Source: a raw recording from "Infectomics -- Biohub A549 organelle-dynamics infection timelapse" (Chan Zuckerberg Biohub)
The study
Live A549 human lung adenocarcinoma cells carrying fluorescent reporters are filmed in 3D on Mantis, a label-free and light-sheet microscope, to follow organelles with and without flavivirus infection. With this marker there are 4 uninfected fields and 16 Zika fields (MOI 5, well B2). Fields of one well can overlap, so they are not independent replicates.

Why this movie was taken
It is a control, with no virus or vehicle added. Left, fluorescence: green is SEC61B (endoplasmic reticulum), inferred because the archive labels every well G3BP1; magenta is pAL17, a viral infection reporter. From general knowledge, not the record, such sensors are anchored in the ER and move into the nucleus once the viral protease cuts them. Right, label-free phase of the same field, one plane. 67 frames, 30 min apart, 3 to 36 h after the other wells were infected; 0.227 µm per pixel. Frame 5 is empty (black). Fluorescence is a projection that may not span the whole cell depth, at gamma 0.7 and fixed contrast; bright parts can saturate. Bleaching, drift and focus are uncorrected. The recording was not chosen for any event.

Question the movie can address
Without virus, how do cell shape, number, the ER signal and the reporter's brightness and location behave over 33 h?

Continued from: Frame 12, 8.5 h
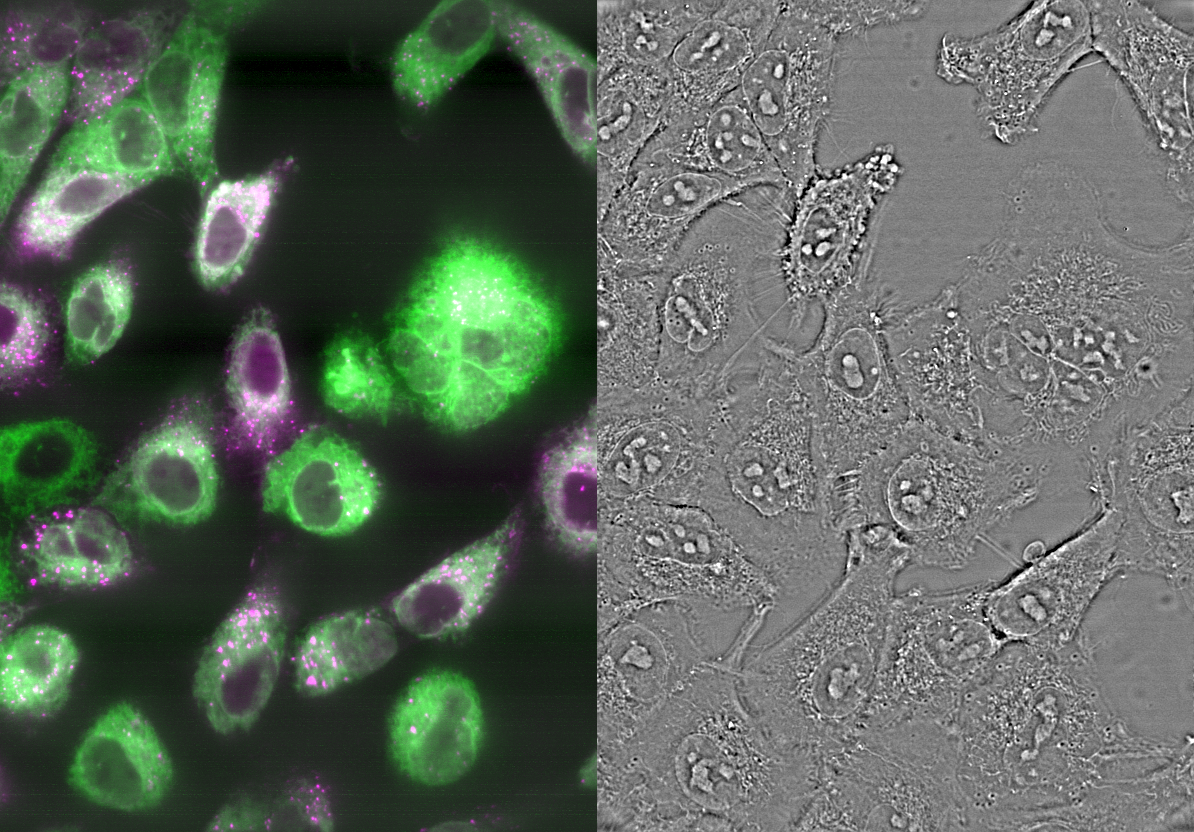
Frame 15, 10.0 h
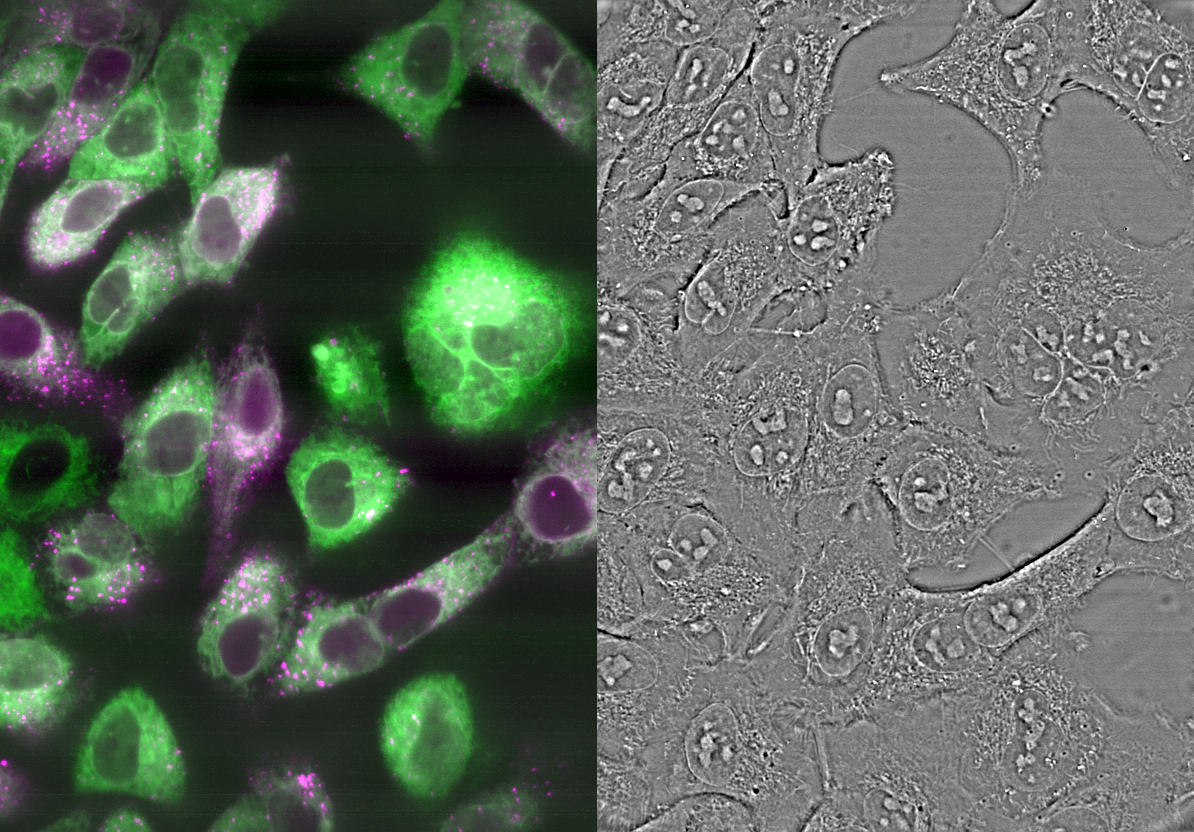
The cells are flattening and spreading toward one another around the open space. The reporter-rich upper cell has smoothed most of its blebbing margin and flattened against its neighbours, keeping its nucleus and nucleoli; that supports contractile migration over mitosis. The top cell's lower protrusion has drawn out into a slender process reaching the multipolar cell's sheet. The concave margins between contacts probably reflect actomyosin tension between adhesions.

The two bodies of the wedge-shaped pair regained contact by 9.0 h, and by 10.0 h their nuclei lie side by side beneath one taut margin. After the gap at 8.5 h, two cells sliding back over each other fits best, although one binucleate cell whose cytoplasm had stretched thin is not excluded.

The nucleus-free product remains spread in phase, but its SEC61B has shrunk toward a few dense globules, perhaps ER collapse as it loses nuclear supply. The multipolar cell keeps its ER-lined clefts.

The cell with nuclear reporter has extended a long, reporter-bearing tail, with no general nuclear shift elsewhere.

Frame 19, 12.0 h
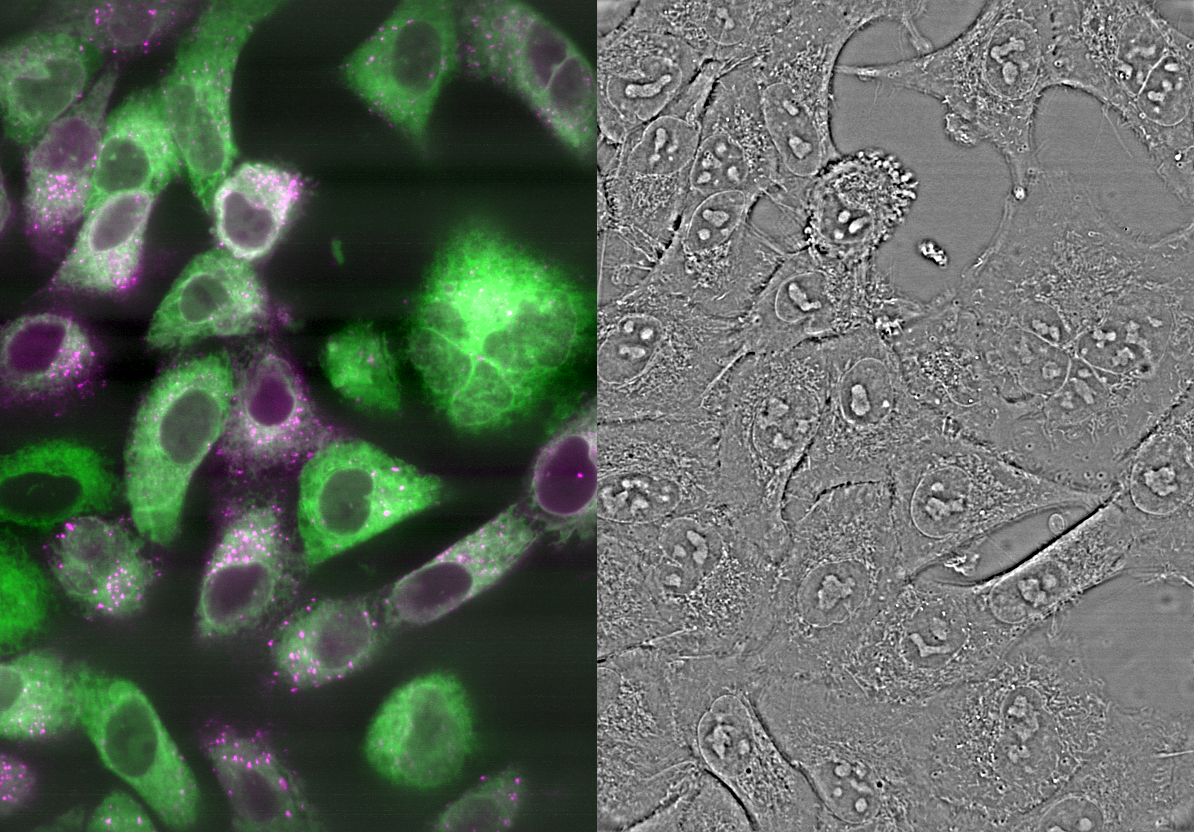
The cells are alternating between contraction and spreading, with no division evident. The reporter-rich upper cell rounded and blebbed at 10.5 h, respread with a ruffled edge by 11.0-11.5 h, then blebbed again at 12.0 h. Its indented nucleus and nucleoli persist throughout, ruling against mitosis; repeated actomyosin contraction with weak adhesion is probable. A small SEC61B-containing fragment now lies in the gap, perhaps shed by a neighbour, though its origin was not seen.

The wedge-shaped pair has parted: each nucleus now has its own SEC61B-filled cytoplasm, so two overlapping cells fits better than binucleation. A SEC61B-rich neighbour has extended a pointed process toward one of them, narrowing the gap.

The nucleus-free product's dense globules have loosened into a hazier SEC61B patch, so my suggestion of ER collapse looks premature. The multipolar cell keeps its clefts.

The central cell retracted its long tail and broadened. Its nuclear reporter persists, at roughly half to 0.7 of the surrounding cytoplasm, so this signal can last at least 9 h without virus; other cells show no general nuclear shift.

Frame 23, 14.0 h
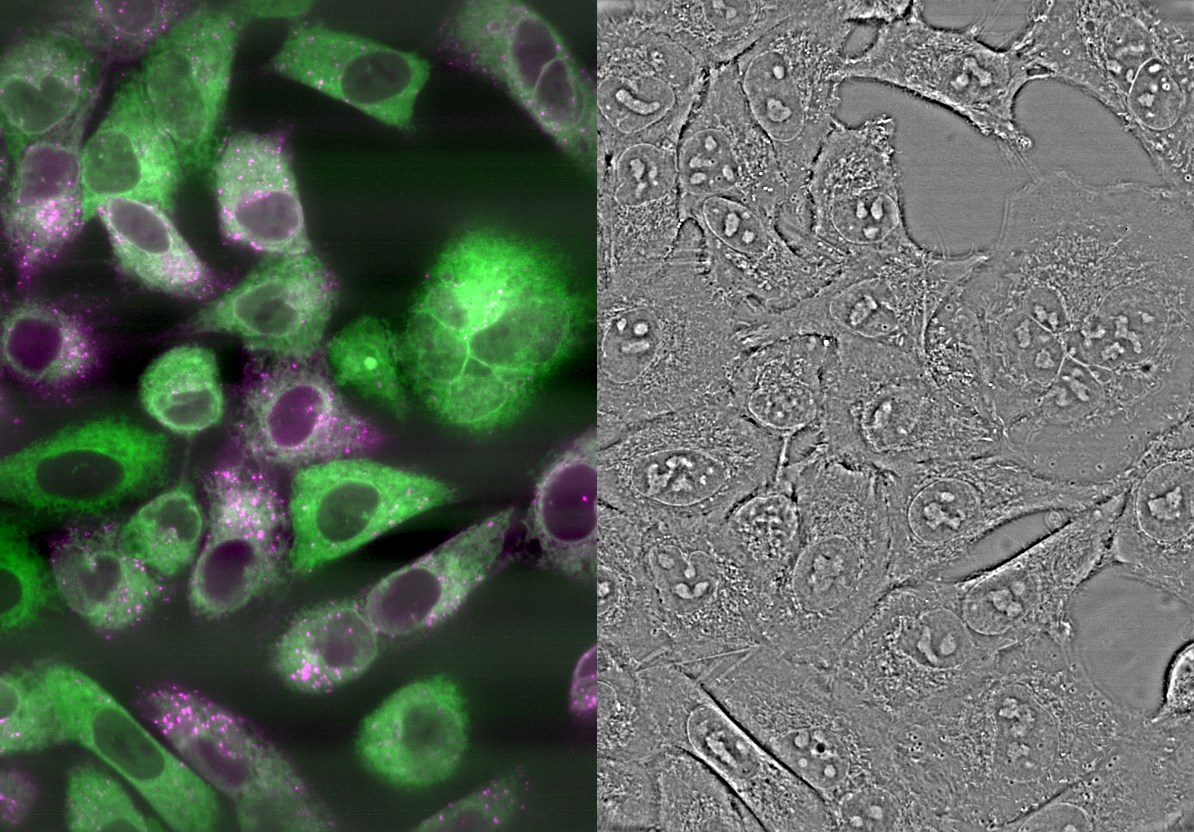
A spread interphase cell in the centre has divided. By 12.5 h its upper part had rounded up and SEC61B membranes threaded among irregular dark patches, probably chromosomes after nuclear envelope breakdown. By 13.0 h ER ringed a compact central clearing, consistent with a spindle-stage cell, although a tail remained unretracted. By 13.5 h two bodies lay along that tail's axis; in other cells, edge retraction during mitotic rounding correlates with the spindle axis (PMC4910015). At 14.0 h a thin SEC61B-bearing strand, probably an intercellular bridge, still links them as nuclear outlines re-form, so abscission is probably incomplete.

The reporter-rich upper cell respread, blebbed again at 13.0 h, then flattened by 14.0 h. The top cell has shortened its slender process toward the multipolar cell by 14.0 h and lengthened sideways. The nucleus-free product has kept a compact SEC61B globule since 12.5 h, so its ER reorganization is at least partly persistent. A rounded cell at the lower right is of uncertain fate. Nuclear reporter persists in some cells without a general shift.

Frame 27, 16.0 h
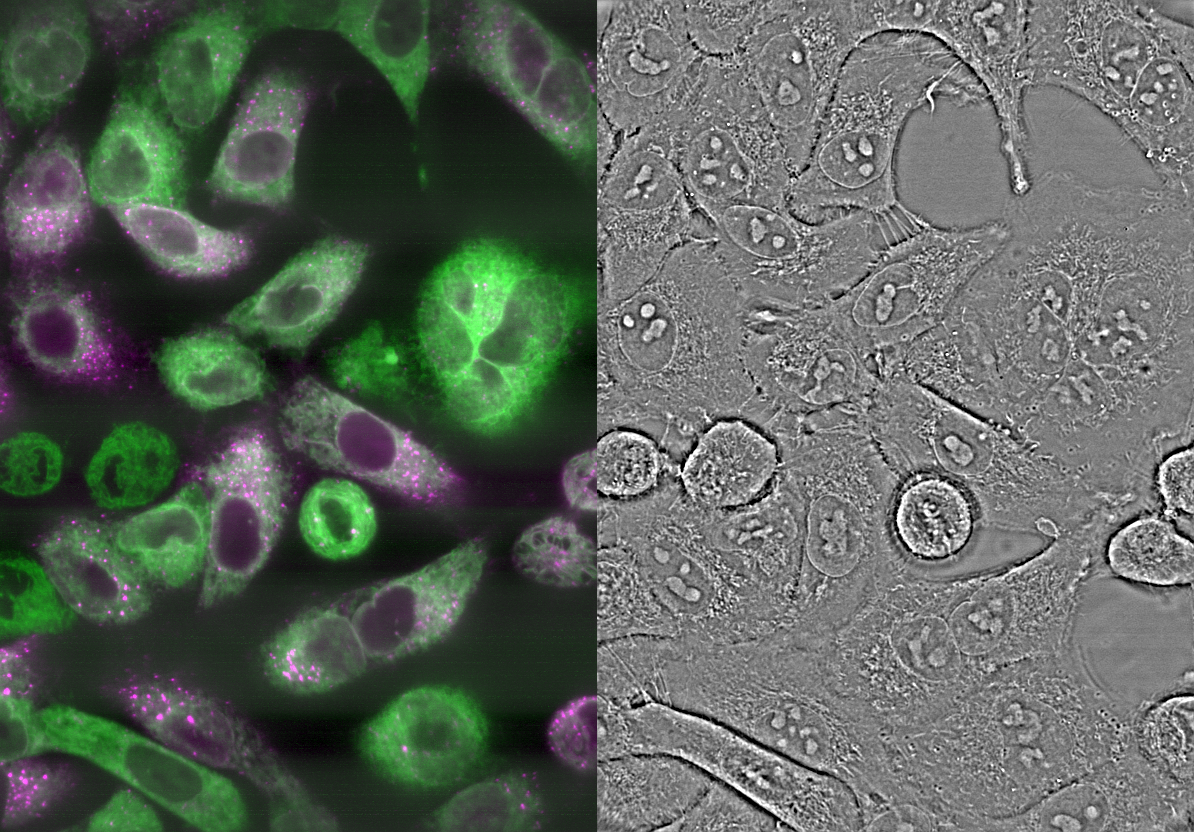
Three cells have entered mitosis within about an hour, showing that this virus-free culture is still proliferating. At the left, a spread cell kept its SEC61B-rimmed nucleus until 15.0 h, rounded by 15.5 h with one tail still attached, and by 16.0 h formed two bodies along that tail's axis. Facing dark bars in its ER, probably separated chromosome sets, suggest late anaphase or telophase; this repeats the tail-aligned division seen earlier. A reporter-bearing cell at the right edge also rounded and split. The triangular central cell has been round since 15.5 h, its ER forming a shell around a cleared centre, probably at metaphase.

The earlier daughters' strand faded after 15.0 h and is gone as they respread, consistent with abscission or breakage.

The reporter-rich upper cell advanced beneath the top cell's arch, pulling retraction fibres from its neighbour, while the top cell sent a slender process back to the multipolar sheet. The nucleus-free product stays spread, its globule smaller. Dividing and interphase cells show no general shift of reporter into nuclei.

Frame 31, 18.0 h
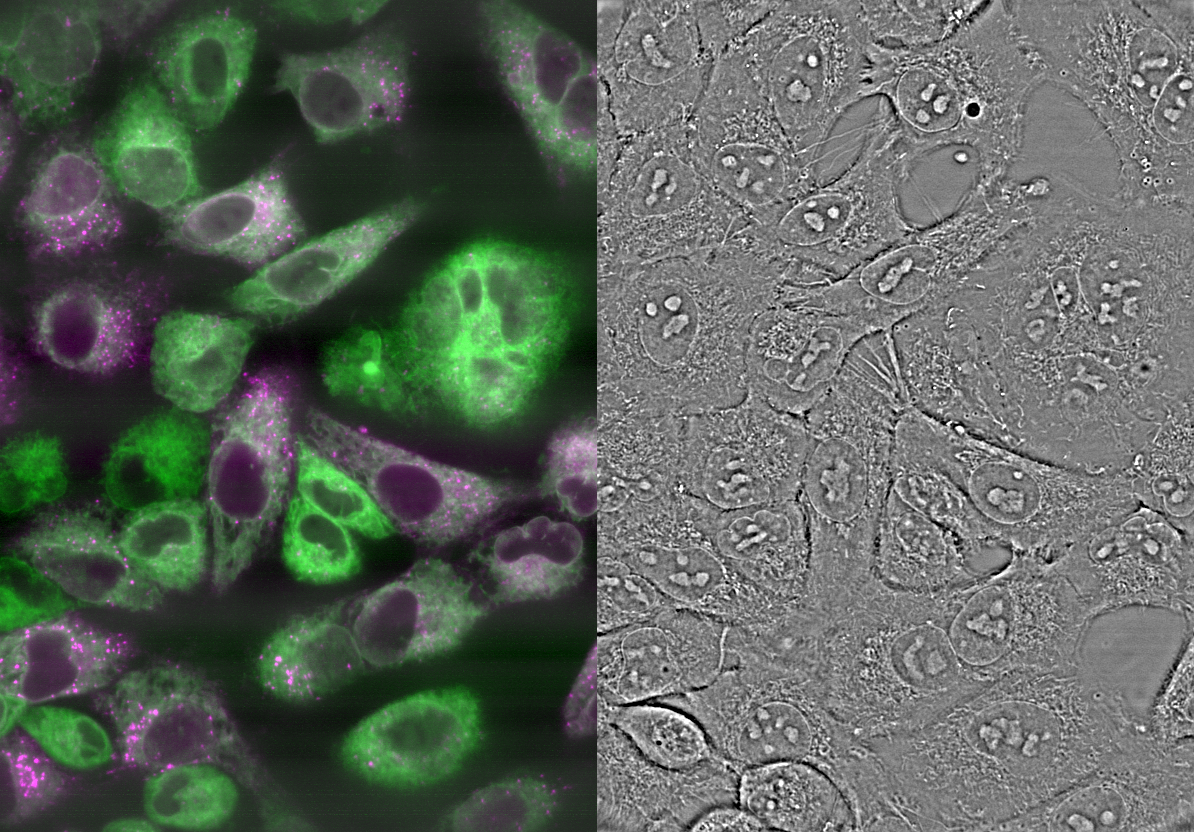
The cells rounded at 16.0 h have finished dividing and are rebuilding interphase nuclei. The central cell stayed round, its ER shell around a cleared centre, through 16.5 h, then became two by 17.0 h; both daughters now lie flat with SEC61B-rimmed nuclei. The left pair had already spread by 16.5 h, with nucleoli appearing in phase soon after. In a right-edge daughter, several ER-lined nuclear compartments have consolidated into one broadly lobed nucleus, perhaps by fusion of separately enclosed chromosome groups.

At the lower left, the elongated cell contracted and then formed two blebbing bodies along its former long axis by 17.5 h. They are respreading with a thin strand between them, probably an intercellular bridge.

The top cell withdrew its process by 17.5 h, leaving remnants on the multipolar sheet, while the reporter-rich cell spread into that space. The nucleus-free product's globule is bright again, so its earlier shrinkage was not progressive. The new daughter nuclei remain low in reporter, with no general nuclear shift.

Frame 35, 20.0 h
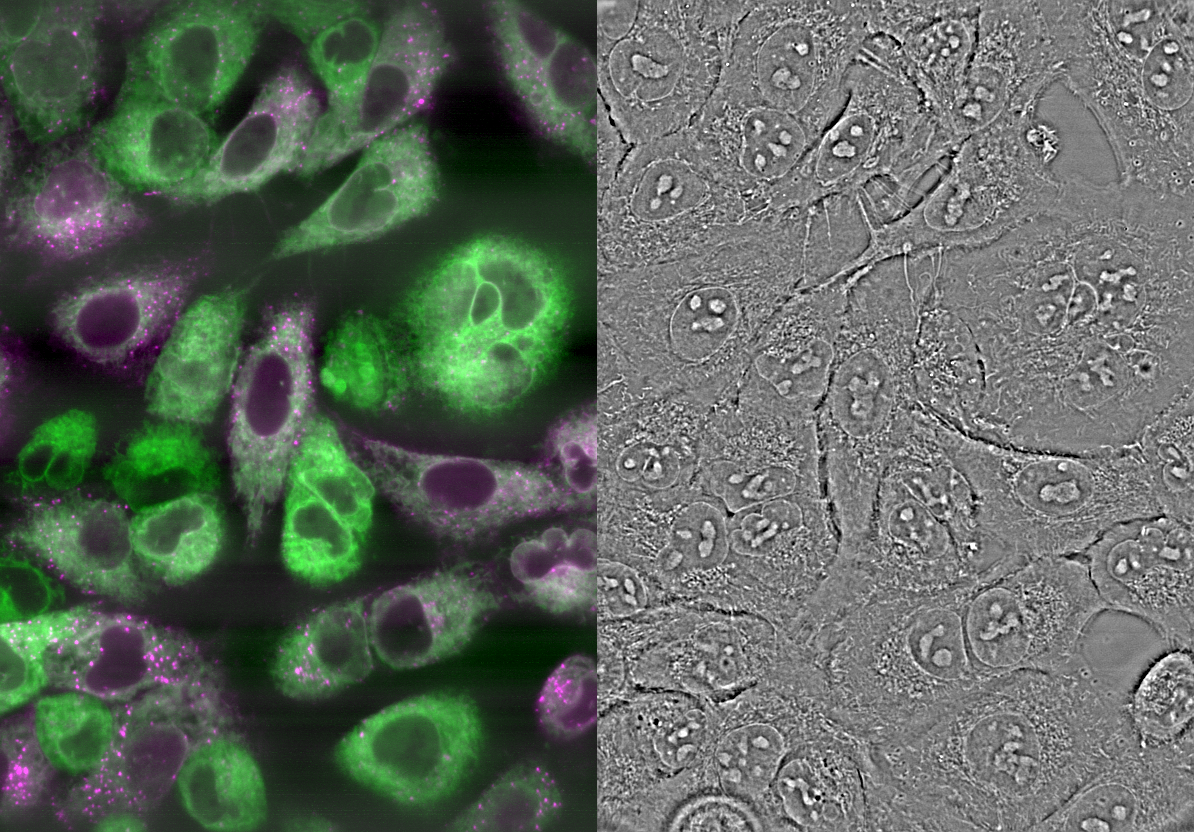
The upper cells are closing the gaps between them by directed migration. The spindle-shaped cell with the folded nucleus moves up toward the reporter-rich upper cell, its ER-filled front broadening while its rear narrows into a tail. By 19.0-19.5 h the rear draws out fine SEC61B-bearing strands toward its neighbour and the nucleus-free product, probably retraction fibres or membrane tethers. A second reporter-bearing cell, to the left, turns and extends toward the same upper cell, and one of the two openings below it is nearly gone.

The lower-left daughters have flattened and their connecting strand is no longer visible. A separate cell at the bottom edge beside them has stayed rounded since about 18.0 h. A rounded, rough-surfaced cell at the top edge spreads and shows an ER-rimmed, indented nucleus by 20.0 h; it may be a newly divided daughter, but no division was seen.

The nucleus-free product's single globule has become several, yet its ER persists over 16 h after division. In the multipolar cell, SEC61B now rings a small nucleolus-bearing compartment, favouring separate nuclei. The reporter still shows no general nuclear shift.

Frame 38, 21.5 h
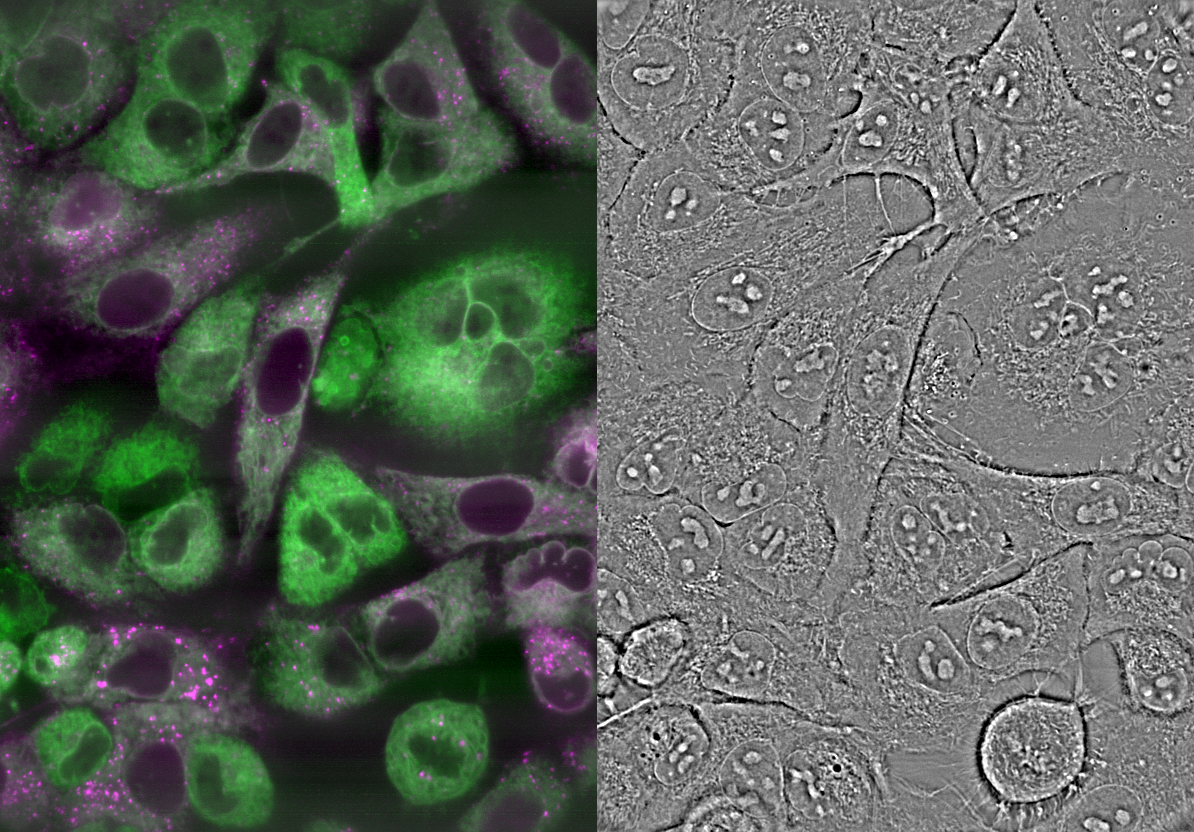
One cell at the lower right has entered mitosis. Its nucleoli gave way to thread-like texture in phase by 20.5 h, probably condensing chromosomes. By 21.0 h SEC61B ran among irregular dark patches with no clear nuclear rim, consistent with envelope breakdown, and by 21.5 h it had rounded on retraction fibres with ER around a cleared centre, probably in prometaphase. At the lower-left edge, a cell rounded by 21.0 h and is now two bodies, probably an ordinary division.

The upper cells keep closing gaps. One SEC61B-rich cell pushed a broad process between its neighbours by 21.0 h, meeting the folded-nucleus cell as that cell's tail thinned and retracted. A spindle-shaped cell with weak nuclear reporter, which has moved up beside the nucleus-free product, then extended a slender tip to the same contact. The small opening that lay between the upper cells is now filled.

The nucleus-free product's globules now include ring-like profiles, perhaps ER whorls or ER-lined vacuoles, while the multipolar cell keeps its clefts. Reporter puncta remain cytoplasmic, with no general nuclear shift.

